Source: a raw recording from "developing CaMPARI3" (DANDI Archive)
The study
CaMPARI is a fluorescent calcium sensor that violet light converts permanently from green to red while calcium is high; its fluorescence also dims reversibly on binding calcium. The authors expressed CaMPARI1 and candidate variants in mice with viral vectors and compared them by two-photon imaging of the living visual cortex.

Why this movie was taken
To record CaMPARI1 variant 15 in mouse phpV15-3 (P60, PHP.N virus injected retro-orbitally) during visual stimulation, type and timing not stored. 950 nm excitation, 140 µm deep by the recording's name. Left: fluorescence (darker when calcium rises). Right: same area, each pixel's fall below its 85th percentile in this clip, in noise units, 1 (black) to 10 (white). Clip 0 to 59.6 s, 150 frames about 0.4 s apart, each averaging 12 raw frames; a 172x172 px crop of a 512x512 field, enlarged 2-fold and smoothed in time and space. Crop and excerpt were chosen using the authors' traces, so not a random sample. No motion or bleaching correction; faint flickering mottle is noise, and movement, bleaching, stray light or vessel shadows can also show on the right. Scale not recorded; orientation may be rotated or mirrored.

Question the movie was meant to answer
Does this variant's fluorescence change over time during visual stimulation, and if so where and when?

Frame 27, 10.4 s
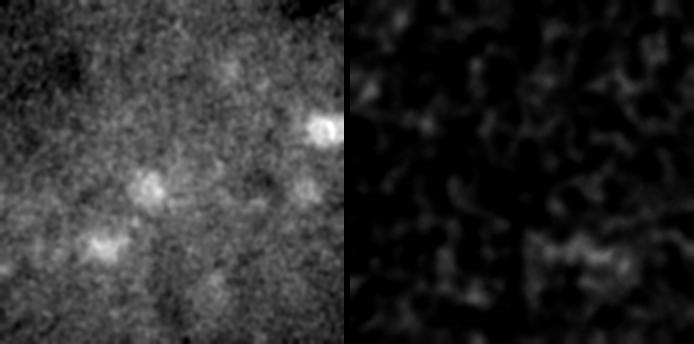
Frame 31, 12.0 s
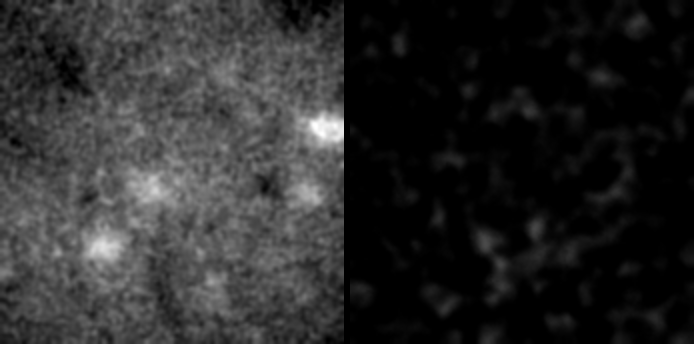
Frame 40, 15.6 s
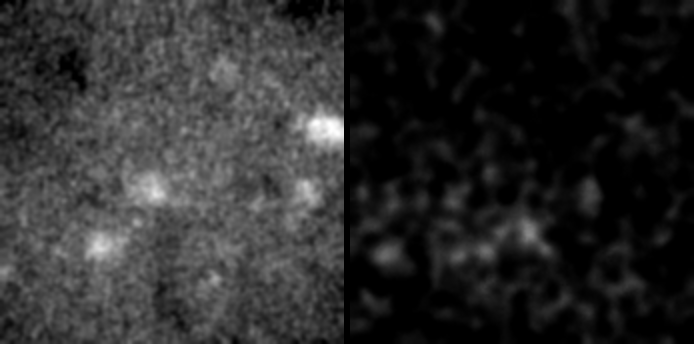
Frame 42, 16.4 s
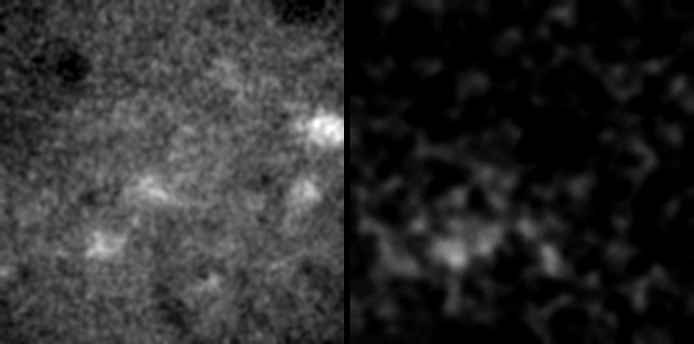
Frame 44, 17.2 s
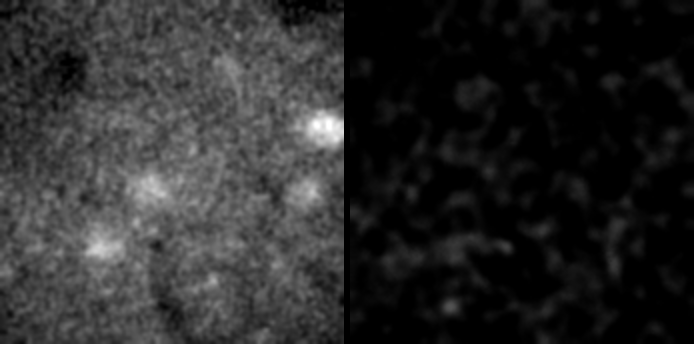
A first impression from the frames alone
Whole-soma reversible dimming whose fall and recovery take about equally long. Seen: the soma fades from about 14.8 s, is about 19% below its bright level at 16.4 s and is back by 18.0 s, holding its place and outline. The fall and the recovery each take about 1.6 s. Known: burst-evoked somatic calcium usually rises faster than it clears, and the notes cite slow calcium release for the original CaMPARI (PMC6202339). Inference: the near-symmetry and quick return mean either that this variant lets go of calcium fast, which matters for choosing a sensor, or that absorption or focus shaped the event. The time smoothing also makes short events look symmetric, so the shape is suggestive only.

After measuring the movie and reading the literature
One brief neuron dimming with a quick recovery
One neuron carrying a calcium sensor in a living mouse brain dimmed for just under two seconds and recovered about as fast as this smoothed movie can show, but the equal-looking fall and rise come largely from the smoothing, and only 1 of 28 comparable events in sister movies was similarly quick.

What could not be tested comes first: there is no calcium-insensitive channel, focus reference, unsmoothed recording or original CaMPARI1 movie, so the cause of this dimming is unproved.

CaMPARI darkens when it binds calcium, so a brief fade of a cell body can report activity, and how soon the light returns depends on how quickly calcium leaves and the sensor lets go. The first reader saw one such fade with equal fall and return and asked whether the sensor is fast or an artefact intervened.

The fade is real: one event in one soma. It loses 9-10% of raw counts, about 20% above the display floor, reaching its trough at 16.4 s and back by 18.0 s. The cell keeps its place and outline; surrounding neuropil dims less.

The equal legs carry little information. Temporal smoothing alone makes an instantaneous step last 0.71 s at 20-80%. The recovery takes 0.63-0.78 s, near that limit; the fall about 1.0-1.25 s. Noise alone produces such a difference in 34-50% of simulated fast-sensor events. Averaging therefore could produce the symmetry, though not the dip; excerpting guaranteed that a large dip would be shown.

The quick return gives only a loose limit. Over several pulse lengths, so quick an event arises in 1-15% of simulations at a release time of 0.7 s and 2-3% at 3.4 s, the value of purified CaMPARI1. CaMPARI1-like release is disfavoured if calcium was the cause; CaMPARI2-like release, 0.70 s, is not excluded.

Sibling movies do not strengthen this. Somata dim reversibly in 3 of 3 other variant-15 movies and, above the same threshold, 0 of 2 variant-12 movies, but only 1 of 28 usable events is similarly quick. Many siblings follow an 8 s cycle, as expected of a related grating protocol; their long dips may be sustained calcium. This event falls in the inferred gray period and its soma lacks the cycle. It also spreads further into neuropil than seven sibling measurements. Sideways movement is too small to explain it, but axial movement is open, and the structure test was inconclusive.

I put a local, probably spontaneous calcium event at about 55%, axial movement 25%, absorption 10%, noise with selection 10%. Reversible CaMPARI dimming in V1 and faster-releasing variants are in print; no source paper was found. What remains new is only a hint that variant 15 releases calcium faster in vivo than CaMPARI1.

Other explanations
1. Axial or tissue movement, about 25%, not testable with one plane. For: uncorrected movie; dim patch moves toward the soma over 15.2-16.4 s; diffuse spread; quick return with overshoot (336 after against 329 before); local image correlation drops at the event, though dimming also does this. Against: lateral shift under 1 display px; widths and blur term near normal; shift of 8 px or blur of 4 px gives only -9 or -4.5 units on average, although blur of 8 px gives -15.7. Event map against fine structure r -0.22, null SD 0.12: inconclusive.
2. Absorption or vessel shadow, about 10%. For: neuropil dims about 8%, soma 18% above a floor of 195; GFP neurons dim with gratings (PMC12119086). Against: unequal loss in soma and adjacent neuropil, recovery within about a second. Unknown offset makes the fractions approximate.
3. Noise plus selection, about 10%: see z -4.3 and -8.7 and the choice of clip.
4. Temporal smoothing as the reason the legs look equal, about 80% and compatible with all of the above: it stretches a step to 1.07 s at 10-90%.
5. Slow sibling recoveries may reflect calcium remaining high, so they bound the sensor only from above.

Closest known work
Nearest: PMC6202339 (opened): purified CaMPARI1 k_off 0.29/s, CaMPARI2 1.43/s; CaMPARI1_W391F-V398L releases calcium four times faster; kinetics in cultured neurons in Supplementary Fig. 6, not viewable. Same: fast-releasing CaMPARI variants. Differs: not variant 15, kinetics not measured in vivo.
PMC9871923 (opened): reversible dimming of CaMPARI1/2 neurons in mouse V1 at 950 nm; the Fig. 4A caption says example traces are shown. Same signal; no recovery kinetics in the passages I read and no variant 15.
PMC12119086 (opened): GFP dims in V1 through haemodynamic occlusion; relevant to absorption.
PMC7318612 (opened): axial motion changes V1 bouton signals; relevant to movement.
PMC10570384 (opened): CaMPARI mapping in mice, including a PHP.N CaMPARI2 virus; no such kinetics in the passages read.
Left as new: only an unconfirmed hint of faster release for variant 15 in vivo.

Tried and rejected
Lateral displacement: rejected, too small. Modest pure blur: rejected; axial displacement remains open. Whole-field brightness change: rejected, z -1.2. Stimulus-locking: not supported for this soma (the phase is inferred from other movies and a related protocol, timing not stored), although cell 306,191 of the same clip does show the 8 s component (0.33, rank 0.05).
Corrected after re-checking: my first count of quick siblings (2 of 3 movies) used the shallower baseline and so shortened recoveries on slopes; with full recovery, the two other2 frame-107 events take 1.65 and 1.44 s and other5 frame 48 takes 2.42 s. My first limit (tau >=0.7 s in about 1%) used one pulse length and a tight criterion; it is withdrawn. 'Fall slower than recovery' is not significant.
Free exponential fits hit their bounds (tau_on 3 s, tau_off 0.01 s) and are not used. First phase script failed part-way, repeated in a check. other2 f61 (recovery depth 1.0 unit) excluded. Variant-12 clips had no event above threshold and no original CaMPARI1 movie was on offer, so variants were not compared.

